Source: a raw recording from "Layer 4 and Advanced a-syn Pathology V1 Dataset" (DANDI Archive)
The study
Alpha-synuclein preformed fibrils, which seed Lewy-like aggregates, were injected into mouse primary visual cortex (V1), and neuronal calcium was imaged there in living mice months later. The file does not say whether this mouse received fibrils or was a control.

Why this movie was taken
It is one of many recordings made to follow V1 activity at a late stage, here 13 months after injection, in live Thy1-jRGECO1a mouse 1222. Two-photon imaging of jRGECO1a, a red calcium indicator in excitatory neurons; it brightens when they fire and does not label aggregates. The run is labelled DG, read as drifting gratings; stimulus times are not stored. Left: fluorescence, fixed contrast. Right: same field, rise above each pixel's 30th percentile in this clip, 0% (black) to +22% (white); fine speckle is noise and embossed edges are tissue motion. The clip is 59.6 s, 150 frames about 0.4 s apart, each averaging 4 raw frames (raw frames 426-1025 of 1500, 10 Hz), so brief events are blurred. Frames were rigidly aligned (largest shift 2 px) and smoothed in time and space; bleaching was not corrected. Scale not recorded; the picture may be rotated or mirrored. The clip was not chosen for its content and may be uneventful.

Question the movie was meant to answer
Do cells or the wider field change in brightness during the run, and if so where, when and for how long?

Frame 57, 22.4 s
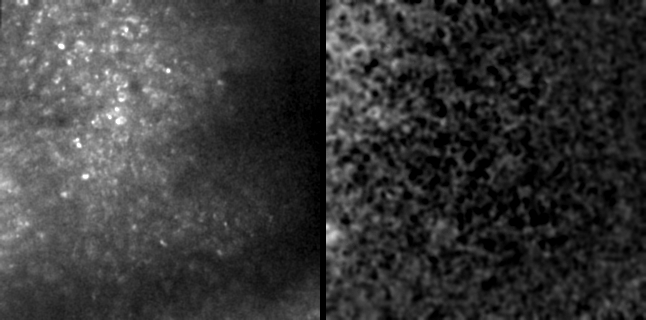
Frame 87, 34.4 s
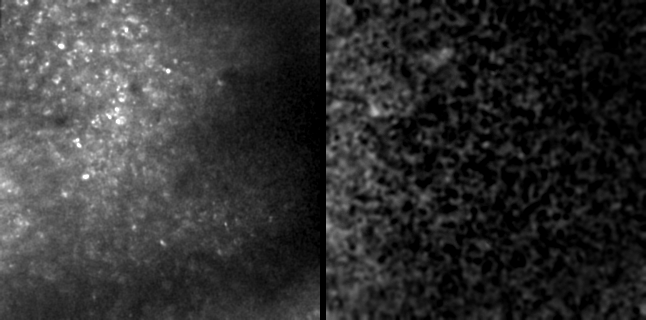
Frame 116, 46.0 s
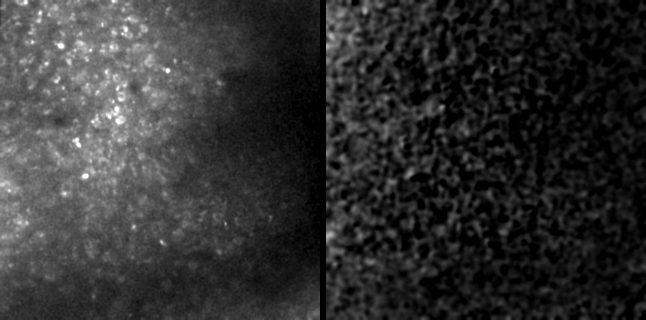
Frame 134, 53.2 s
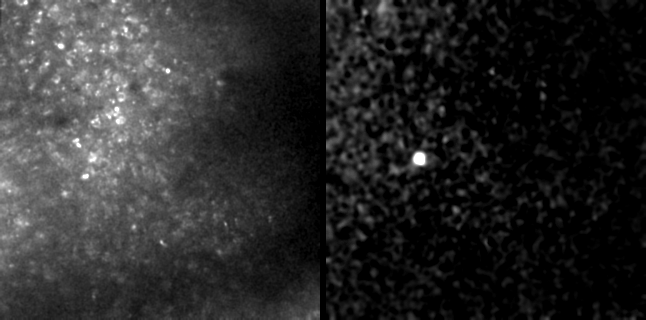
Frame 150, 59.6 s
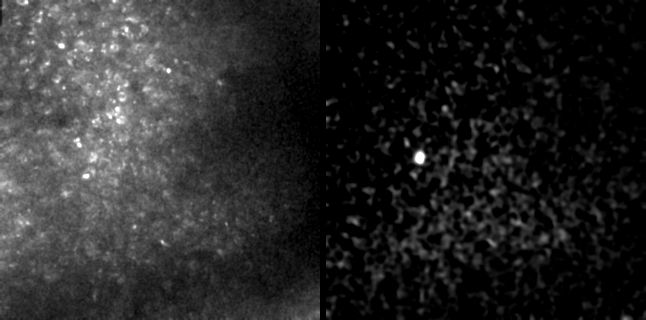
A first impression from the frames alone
One excitatory neuron switches to a high-calcium plateau that ignores the population rhythm. Seen: this soma is not distinct in the rise map before about 51.6 s. It then saturates the map by 52.4 s and stays there to 59.6 s, while the network swells weakly near 54 and 58 s. Earlier notes put the fluorescence plateau about 45% above its prior level, sagging to about 35%, with no steps at the swells. The bright area narrows slightly by 59.6 s. Established: jRGECO1a fades within about a second or so of a single burst, so eight seconds needs continued calcium entry or poor clearance. Inference: persistent high-rate firing, a plateau state, local hyperexcitability, or failing calcium handling in an aged or diseased cell. Treatment is unknown, so no link to alpha-synuclein can be made. Neighbours stay steady and no dark partner edge appears, which argues against movement.

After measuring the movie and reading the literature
One quiet neuron abruptly stays bright with calcium
In a living mouse's visual cortex, one quiet nerve cell brightened by about half in roughly two seconds and stayed bright for at least 7 seconds until the clip ended, while the cells around it did not change; why it did so is untested.

The tests that would settle the cause could not be run: raw frames 1026-1500, stimulus times, spikes, treatment and histology are not available. What follows is one cell in one clip.

Seen: a quiet, soma-sized object in the visual cortex of mouse 1222 brightened from 2% at 51.2 s to 51% at 53.2 s and held 42-52% to the last frame. Of 228 bright spots in the field, only the two inside this cell's footprint stepped by more than 8%. Local detail matched its earlier image as well as two earlier periods matched each other (0.988 vs 0.990), using a measure that drops to 0.971 if a fifth of the texture is replaced. Unclipped rim pixels show the same plateau, sagging from about 40 to 31%.

Three other active cells in the clip fell most of the way back in 1.2-1.6 s, and published half-decay in such mice is under 0.2 s. Calcium was therefore probably kept high by continued entry or poor removal. Averaging cannot create a 7 s event but can fuse repeated bursts: trains about 0.5-1 s apart, depending on decay, would look as smooth as this.

The claim that the cell 'ignores the rhythm' is not supported as a switch. Before onset it followed the ~4 s swells about as much as its surround (0.87 vs 0.80), and the late swells are too weak to test. The bright area does not steadily narrow.

Sustained or repeated firing is the simplest cause (inference, ~60%). Against calling it ordinary, six long-elevated cells in the same mouse at 11 months stayed up for only 2.4-6.8 s and less evenly (CV 0.14-0.29 vs 0.06). One of five other movies has a comparable isolated event: a smaller object in mouse 1160, up at ~13.5 s and still 26-40% above baseline in the last seconds; it may be a process, and slow drift or bleaching may shape its decline. Failing calcium clearance therefore stays a rival (18-20%), and a grating response is not excluded.

No link to alpha-synuclein is possible, because injected mice are not identified. The nearest paper by model, PMC8643497, reports heightened activity but unaltered transient kinetics after fibrils. The nearest by event, PMC13247236, describes plateau-like events in single hippocampal neurons. No source paper was found. What remains new is a single clean example. Reading the remaining 47 s of raw frames would show whether the cell recovers.

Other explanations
1. Failing calcium clearance or a pathological plateau (about 18-20%). For: previously quiet, unusually smooth, slow sag, and the object in 1160 that declines over ~25 s. Against: no recovery seen here, no injection status or aggregate label; closest PFF study found transient kinetics unchanged.

2. Response to one grating (about 7%). For: DG run, ~4 s rhythm (0.254 Hz). Against: outlasts a full cycle; begins ~1 s after the 50.4 s swell; none in the preceding 51 s. Stimulus times are not stored, so not excluded.

3. Non-neuronal cell (about 3%). Thy1 expression argues against; one cell's identity is unproved.

4. Indicator photoswitching or lysosomal change (about 3%). jRGECO1a accumulates in lysosomes; graded whole-soma onset and steady neighbours argue against.

5. Focus change (<2%). Neighbours steady; the focus measure would reveal a 20% blend.

6. Bleaching, gain, display or clipping (<1%). Annulus steady, unclipped rim shows it.

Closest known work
PMC8643497 (opened in passages), the nearest by model: awake mice 9 months after striatal PFF; more activity, larger transients, more synchrony, kinetics unaltered. Differs: GCaMP6s, somatosensory layer 2/3, population statistics; no isolated plateau in the passages read.

PMC13247236 (opened in passages), the nearest by event: spontaneous plateau-like somatic calcium events in single CA1 neurons. Differs: hippocampus, task-linked, duration not established in the passages read.

PMC6181368 (opened in passages): Thy1-jRGECO1a, half-decay 110-180 ms, lysosomal accumulation. Kinetic yardstick only.

PMC7195480 and PMC7328672 (not opened, abstracts): raised mitochondrial calcium precedes neuronal death in an Alzheimer's model; different sensor and disease.

Left as new: one example in aged V1 with jRGECO1a of an isolated >=7 s elevation. That is a new instance, not a new phenomenon.

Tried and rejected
Could processing have made it? The raw panel shows it, so the percentile baseline did not. Averaging and smoothing can slow the onset slightly and merge bursts but cannot hold a brief event for 7 s. Excerpting hides its end.

Results against my reading: events in the 6 chosen 11-month cells are shorter and less smooth. My earlier statement that those cells stay up together for 6-8 s or more is narrowed: after local subtraction the longest runs are 2.4-6.8 s, starting between 49.6 and 54.8 s. Gain of the soma to the swells during the plateau was 2.2 (r 0.54, 16 smoothed frames), which if taken at face value opposes 'ignores'; confounded by sag.

Detector: forward/reversed/inverted hits were main 3/0/8, rec_16238609 2/13/34, 11-month 149/141/286, 1160 10/3/8, 1229 14/7/3, 1163 44/69/117. It is unspecific except for the large top hits here (0.53; inverted <=0.27) and in 1160 (0.48; inverted <=0.33); most listed 1160 secondary hits share frame 80, as a field-wide change would. No rates are given.

1160 caveats: detail correlation pre/plateau 0.997 but pre/late 0.987, and its annulus falls ~6%, so its late decline may be partly bleaching or slow drift.

Field match to the same mouse's two movies: none by translation and flips; arbitrary rotation not tried.

